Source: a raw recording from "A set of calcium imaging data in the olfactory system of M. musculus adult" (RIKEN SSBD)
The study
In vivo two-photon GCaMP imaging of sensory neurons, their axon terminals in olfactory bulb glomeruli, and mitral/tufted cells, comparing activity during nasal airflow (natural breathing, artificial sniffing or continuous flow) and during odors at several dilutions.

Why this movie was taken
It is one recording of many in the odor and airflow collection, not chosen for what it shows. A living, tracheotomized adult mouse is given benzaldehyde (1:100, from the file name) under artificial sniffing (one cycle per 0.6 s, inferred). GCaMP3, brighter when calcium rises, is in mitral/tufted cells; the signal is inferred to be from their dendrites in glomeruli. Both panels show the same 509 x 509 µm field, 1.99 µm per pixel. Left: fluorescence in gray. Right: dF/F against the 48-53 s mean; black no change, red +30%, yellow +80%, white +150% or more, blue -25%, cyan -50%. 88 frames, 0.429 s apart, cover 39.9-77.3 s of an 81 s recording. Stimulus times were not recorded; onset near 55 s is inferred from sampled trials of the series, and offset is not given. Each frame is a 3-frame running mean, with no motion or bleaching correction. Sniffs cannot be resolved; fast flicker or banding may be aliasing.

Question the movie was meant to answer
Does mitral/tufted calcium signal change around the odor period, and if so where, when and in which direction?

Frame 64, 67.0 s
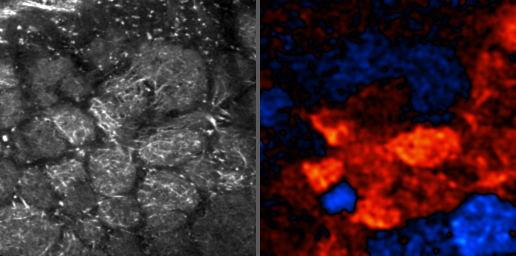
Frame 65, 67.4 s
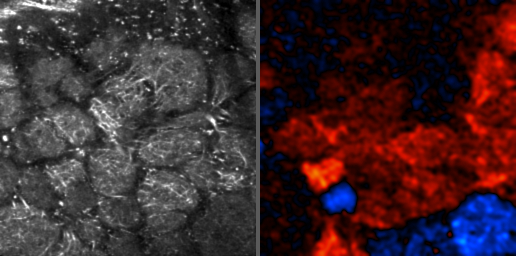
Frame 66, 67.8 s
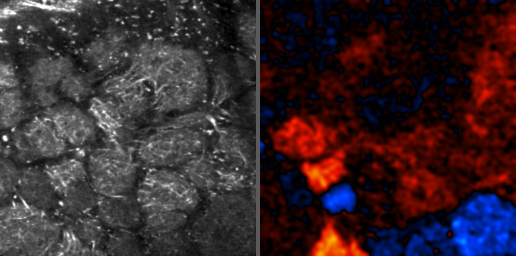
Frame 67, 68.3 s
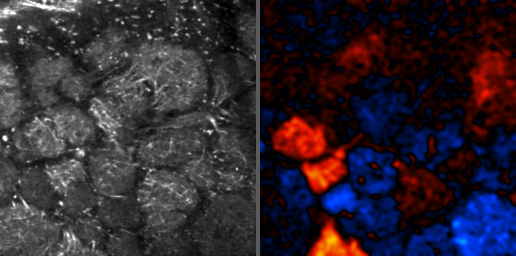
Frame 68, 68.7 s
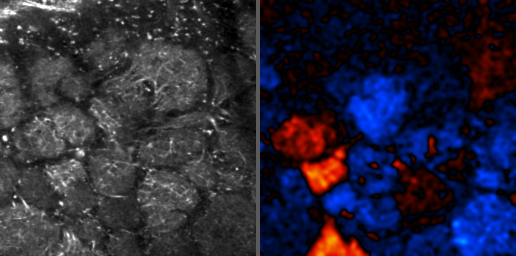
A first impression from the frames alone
One odor-driven glomerulus ignores the offset and climbs for about 8 s to well above its odor-period level. Seen: this glomerulus is moderately driven during odor (about +35%). It does not drop at 67.4-67.8 s when the oval, round and beneath-round glomeruli collapse. It then climbs through about +50% at 70.9 s to about +73% at 75.2 s and is still about +63% at 77.3 s, with a sharp outline and internal texture. Established: GCaMP3 decay takes under a few seconds and cannot make a signal grow after drive ends. Inference: candidates are persistent tuft activity from recurrent glomerular excitation (external tufted cells, dendritic glutamate), slow mGluR1-like depolarization, loss of inhibition that the odor had recruited, or sensory neurons of this receptor that keep firing or are released from odor antagonism while odorant clears. It differs from the fast off-responders, which peak near offset and decay.

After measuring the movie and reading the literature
One smell-driven glomerulus brightens after the smell ends
In both of two recordings of one mouse smelling benzaldehyde, one of seven glomeruli measured as excited by the smell did not shut off with the other six but climbed for about seven seconds to well above the plateau it had held during the smell.

What cannot be tested comes first. There is no air-only trial, no sensory-axon recording, no drug and no second animal, so cause is inferred, and one test came out against the favoured cause.

During about 12 s of benzaldehyde many mitral/tufted tufts brighten, then fall together at 67.5 s, taken as effective offset because stimulus times are not recorded. Of 18 regions measured, seven were odor-excited. In 2 of 2 recordings one of the seven climbed above its odor plateau after offset, and the other six ended below theirs. In the main recording the target goes from about +46% to +93%, and is +81% at the last frame; in the other, from +48% to about +79%, then +70%. The slopes, 5.7 +- 0.8 and 5.1 +- 0.9 % per second on every third frame, lie far outside baseline windows (-0.8 to +1.3). A region drawn only on the other movie's odor-period map shows the same climb in main, +51 to +91%, so selection did not create it. Shifts are 0.3 pixel or less, saturation is negligible, the surround stays low, and the same fine structures are active during and after odor (r 0.89, 0.93). The three-frame averaging blurs about 1.3 s and cannot make a seven-second rise. The excerpt hides the eventual decay.

The first reader's account needs narrowing. In the other recording the post-odor level only regains the onset peak, and there is a small dip at offset. Slow rises after offset also occur in several other regions, but those start from below or near baseline.

My leading explanation, at about 35%, is that drive continues while an odor-recruited suppression lifts. The suppressed tuft below and the bottom-right glomerulus recover over the same seconds (r 0.89-0.95), and in the other recording the target sags as they become suppressed. Against it, the correlation is mostly shared trend: detrended values are 0.25, 0.46, -0.30 and -0.26, and the main recording shows almost no sag (50 to 46%) under equal neighbour suppression. Continued or released sensory firing, about 30%, is nearly as likely. Self-sustained tuft activity is less favoured, as the reported tufted-driven bursts last about 1.5 s (PMC12044044).

The nearest opened paper is PMC8059884, where glutamate input to some glomeruli stays raised after offset and declines slowly. PMC13066794 reports long post-odor glomerular activity that is inverted relative to odor. What is left as new is one odor-excited glomerulus that climbs further after offset. Two likely precedents and the source paper could not be read. This is a repeatable but single-animal, single-glomerulus case of a known kind.

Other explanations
1. Sensory neurons of this receptor keep firing, or are released from block or saturation, while odorant clears; no bulbar inhibition needed: about 30%. For: in PMC8059884 MT calcium closely follows glutamate input and some glomeruli show prolonged input after offset. Against: those decline slowly rather than climb; no axon data here.
2. Self-sustained tuft activity (external tufted recurrence, NMDA, mGluR1): about 20%. For: no collapse, same dendrites. Against: reported tufted-to-mitral bursts last about 1.5 s (PMC12044044), and persistence alone does not predict a climb.
3. An OFF response layered on an ON response (rebound or cortical feedback): about 10%. For: other regions rise above baseline at the same time. Against: the target was never below baseline, and the ON-OFF inversion in PMC13066794 predicts a fall.
4. Artefact or uncontrolled stimulus: about 5%. Drift, bleed-through and display are argued against by; a flow or valve change at offset is not excluded without air-only trials.

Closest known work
Nearest opened: PMC8059884 (passages): glutamate onto mouse MT dendrites, with some glomerulus-odor pairs showing 'prolonged increases that returned slowly to baseline after odorant offset' and others slow facilitating rises during odor. Same: glomerulus-specific activity outlasting odor. Left as new: an odor-excited glomerulus that climbs further after offset, in 2 of 2 trials.
PMC13066794 (opened): MT-dendrite glomeruli with long post-odor activity, anticorrelated with ON. The suppressed-then-rising neighbours fit; this glomerulus is an exception to that population rule, which does not exclude such exceptions.
PMC4219419 (opened): 15 s odors; mitral cells with slow increasing responses and occasional off-responses; no post-offset climb of an odor-excited unit in the passages read.
PMC3578271 (opened): transient offset-locked juxtaglomerular cells. PMC3610170 (opened): offset responses tied to sniff bursts in awake mice. PMC12044044 (opened): tufted-driven depolarization of about 1.5 s. PMC4585128, PMC5951802, PMC8127944 (opened): no such climb in the passages read. PMC11908152: no matching passages.
Not readable: Patterson et al. 2013 (odor afterimage; PMC3761593) and Matsumoto et al. 2009 (odor-induced persistent discharge of mitral cells; title). Either could contain this.

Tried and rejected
Drift, duplicates, saturation, ring bleed-through and detector offset, ROI selection and baseline-slope chance: none accounts for the climb. A different dendrite set after offset: rejected (r 0.89, 0.93). One-trial event: rejected; the files are distinct recordings (baseline noise r -0.10). Test that came out against my reading: detrended co-variation with the suppressed neighbours is weak or negative, and main shows no odor-period sag. Processing: a 3-frame running mean (about 1.3 s) can blur timing and lower standard errors but cannot create a 7 s rise; every-third-frame slopes agree. The dF/F baseline, gamma and blur cannot either, since the rise is in the gray panel. The excerpt ends at 77.3 s of 81 s, so the decay and the true duration are unknown. A single plane cannot rule out a small axial shift, but neighbours in the same plane do not share the rise and structure is unchanged.

